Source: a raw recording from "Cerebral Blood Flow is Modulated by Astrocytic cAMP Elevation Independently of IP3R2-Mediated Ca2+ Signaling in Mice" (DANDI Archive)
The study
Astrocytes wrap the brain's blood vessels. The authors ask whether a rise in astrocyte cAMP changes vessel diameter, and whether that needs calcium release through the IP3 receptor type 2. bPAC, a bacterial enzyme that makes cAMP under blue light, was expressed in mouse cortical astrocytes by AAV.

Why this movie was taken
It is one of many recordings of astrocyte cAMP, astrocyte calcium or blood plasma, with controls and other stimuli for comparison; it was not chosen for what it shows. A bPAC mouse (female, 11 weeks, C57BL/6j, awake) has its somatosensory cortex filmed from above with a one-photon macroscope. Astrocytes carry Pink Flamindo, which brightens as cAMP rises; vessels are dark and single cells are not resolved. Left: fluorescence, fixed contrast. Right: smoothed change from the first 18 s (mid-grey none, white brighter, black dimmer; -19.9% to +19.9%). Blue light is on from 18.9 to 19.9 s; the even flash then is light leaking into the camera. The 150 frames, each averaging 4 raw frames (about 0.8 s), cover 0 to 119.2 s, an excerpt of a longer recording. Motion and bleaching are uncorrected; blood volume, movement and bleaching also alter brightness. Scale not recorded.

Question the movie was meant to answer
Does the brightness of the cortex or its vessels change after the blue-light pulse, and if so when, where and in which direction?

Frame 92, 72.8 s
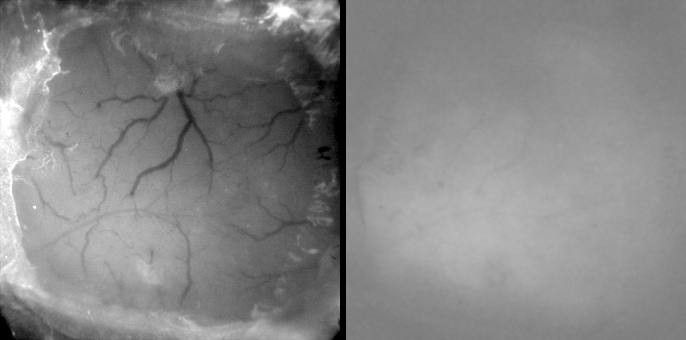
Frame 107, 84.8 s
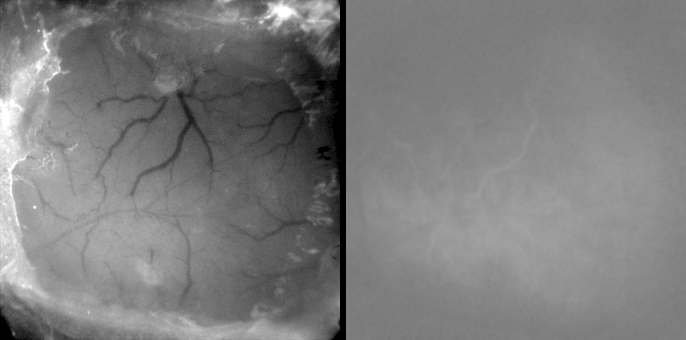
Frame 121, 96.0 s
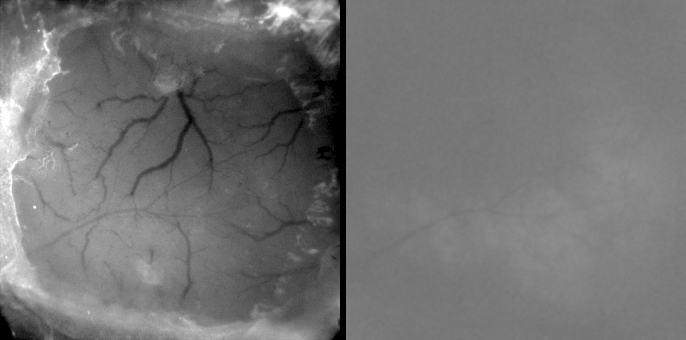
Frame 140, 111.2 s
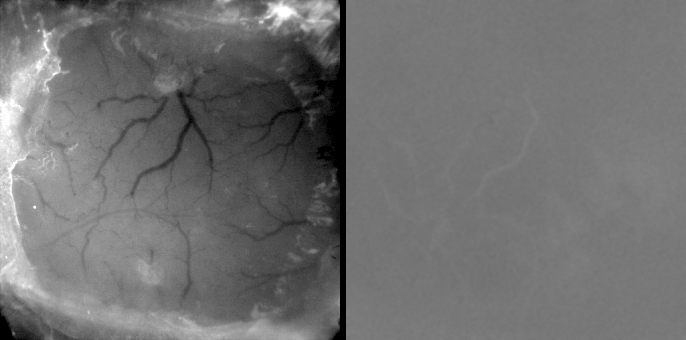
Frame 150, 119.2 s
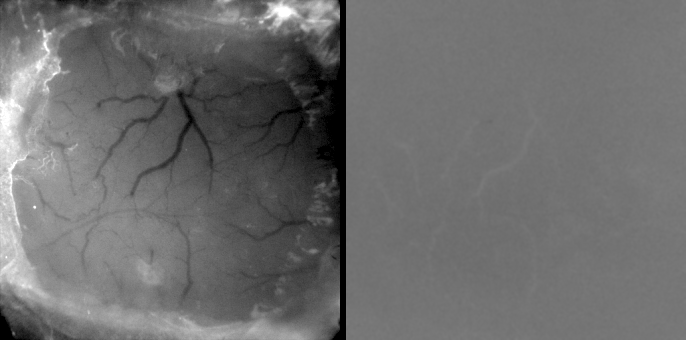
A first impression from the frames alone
The fading cAMP signal breaks into patches that keep their positions for many seconds. Seen: during the plateau the brightening is a smooth gradient, but from about 81.6 s the residue becomes cloudy. Brighter patches recur at nearly the same places at 96.0, 98.4, 101.6 and 104.8 s, including one just above the right half of the arching vessel and one near its left half, and are faint by 108.8-111.2 s. The notes do not describe this texture. Fixed positions through changing blood volume argue against noise and passing haemodynamics. Inference: groups of astrocytes differ in how long they hold cAMP, through bPAC level, phosphodiesterase activity or gap-junction coupling; a sensor ceiling could have hidden these differences earlier. Patchy AAV expression is the simplest alternative.

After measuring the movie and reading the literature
Artificial cAMP signal fades in fixed cortical patches
In two mice whose astrocytes were made to produce the messenger cAMP with blue light, small patches of cortex kept the signal about one to three seconds longer than their neighbours, in the same places on every repeat; whether this reflects uneven gene delivery or the cells' own biology was not tested.

What decides the cause is missing: nobody measured, in these recordings, how much bPAC each place carries, how fast its cells break cAMP down, or whether the sensor saturates. What follows is a firm observation with an untested mechanism.

One second of blue light makes bPAC astrocytes produce cAMP and the cortex brightens for over a minute. As the signal fades it becomes patchy. In the main movie, frames before the pulse do not resemble the late map (|r| at most 0.18 against a partner trial); resemblance climbs gradually from 0.29 at frame 80 to 0.94 at frame 119 within the recording. The patches therefore appear earlier and more gradually than the first reader wrote. Recomputing the change from the left panel, in single frames, gives the same pattern (r = 0.90-0.93), also without dividing by the baseline. Averaging, smoothing, excerpting and drift are thus not its source, though filtering affects apparent patch size.

The patches belong to places. With each recording's early map removed, the late map repeats between two awake trials of one mouse (0.95), under anaesthesia with a longer pulse (0.73), and between two trials of a second mouse (0.96); shifted maps reach at most 0.32. That is 5 of 5 bPAC recordings but only 2 mice. The single control has only a map 5-8 times weaker, although that weak map is itself stable.

The difference is mainly one of timing. Places chosen in one trial and measured in another start nearly equal (ratios 0.99-1.04), yet patches reach 25% of the early signal a median 1.3-2.8 s later: 16 of 17, 16 of 16, 17 of 17, 18 of 24 and 31 of 36 pairs. Random pairs centre near zero. Pairs share gaps, and at 75% the lag is weak (8 of 16 in one trial). Some recordings also carry amplitude differences: late and early maps correlate 0.44-0.66 in the anaesthetised trial and the second mouse.

Visible vessels and the light leak do not match the patches. A slow local capillary response is not fully excluded.

The simplest account is uneven viral bPAC seen through a compressive sensor. The nearest opened paper, PMC5544736, shows dose-dependent duration with this sensor and enzyme in cultured cells. Local differences in cAMP clearance, as reported between regions of female hearts (PMC9858506), remain possible: the lag grows along the decay. But the time course favours this only in the first mouse. New here is only the stable cortical map of decay time; the source paper could not be read. Mapping bPAC afterwards, or blocking phosphodiesterase, would decide.

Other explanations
1) Different cAMP breakdown or gap-junction sharing at equal bPAC, about 25%. FOR: growing lag; in the first mouse patch amplitude follows elapsed time x slope (r = 0.88-0.98) better than slope alone (0.56-0.94). AGAINST: in the second mouse both fits are poor (0.40-0.52 and 0.30-0.50); mixed cells and scatter also give a growing tail.
2) Uneven blue light or skull clarity, 5-8%. AGAINST: leak image r = -0.04 at patch scale, but the leak is not a dose map.
3) Patchy sensor alone, about 3% in the first mouse: it should be strongest at peak signal; early-map r is 0.13-0.28 in its two awake trials but 0.66 in the anaesthetised one. It may contribute in the second mouse.
4) Blood volume, about 5%. AGAINST: no relation to visible vessel distance (r = -0.02, null SD 0.10), pre-pulse frames |r| <= 0.18, present under anaesthesia. A slow local capillary response to cAMP needs a reference channel to exclude.
5) Averaging, smoothing, baseline division, display, drift: rejected as the source, though filtering affects apparent patch size.

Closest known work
Nearest: PMC5544736 (opened, passages). Pink Flamindo with bPAC in HeLa cells; peak and duration depend on light duration; cortical astrocyte cAMP in vivo with drugs. Left as new: a fixed map of decay time across cortex, repeated within an animal.
PMC6981284 (opened, passages): single cortical astrocytes differ in cAMP response size to noradrenaline, not explained by basal probe brightness. Same sensor and tissue; response size rather than decay time, receptors rather than bPAC.
PMC9858506 (opened, passages): female mouse hearts show no regional difference in rise or maximum but slower cAMP decay at the base than the apex, with higher phosphodiesterase activity at the apex. Same logic; different organ, sensor and scale, cause tested with an inhibitor.
PMC10487464 (opened, term search): astrocyte Gq optogenetics and blood flow; no cAMP passages found.
PMC12554215 (not opened; abstract opening): DdPAC in cortical astrocytes; no spatial decay in the part seen.

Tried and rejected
Full-field half-decay maps: common frame fluctuations quantise the crossings, so not relied on; their correlation with amplitude even changes sign between trials (-0.64, -0.44, 0.52, -0.35, 0.12). First registration of the anaesthetised movie failed (r = 0.24); affine alignment gave 0.76. An early inversion (patches about 2% below gaps in pooled means) is not claimed: paired amplitude ratios are 0.99-1.04. Patch contrast peaking at the steepest fall holds in the first mouse (peak 1-12 s after it) and 16130239 (3 s after), not in 16130237 (steepest fall 27.2 s, peak 87.2 s). 1 s against 3 s dose comparison not used: confounded by anaesthesia.

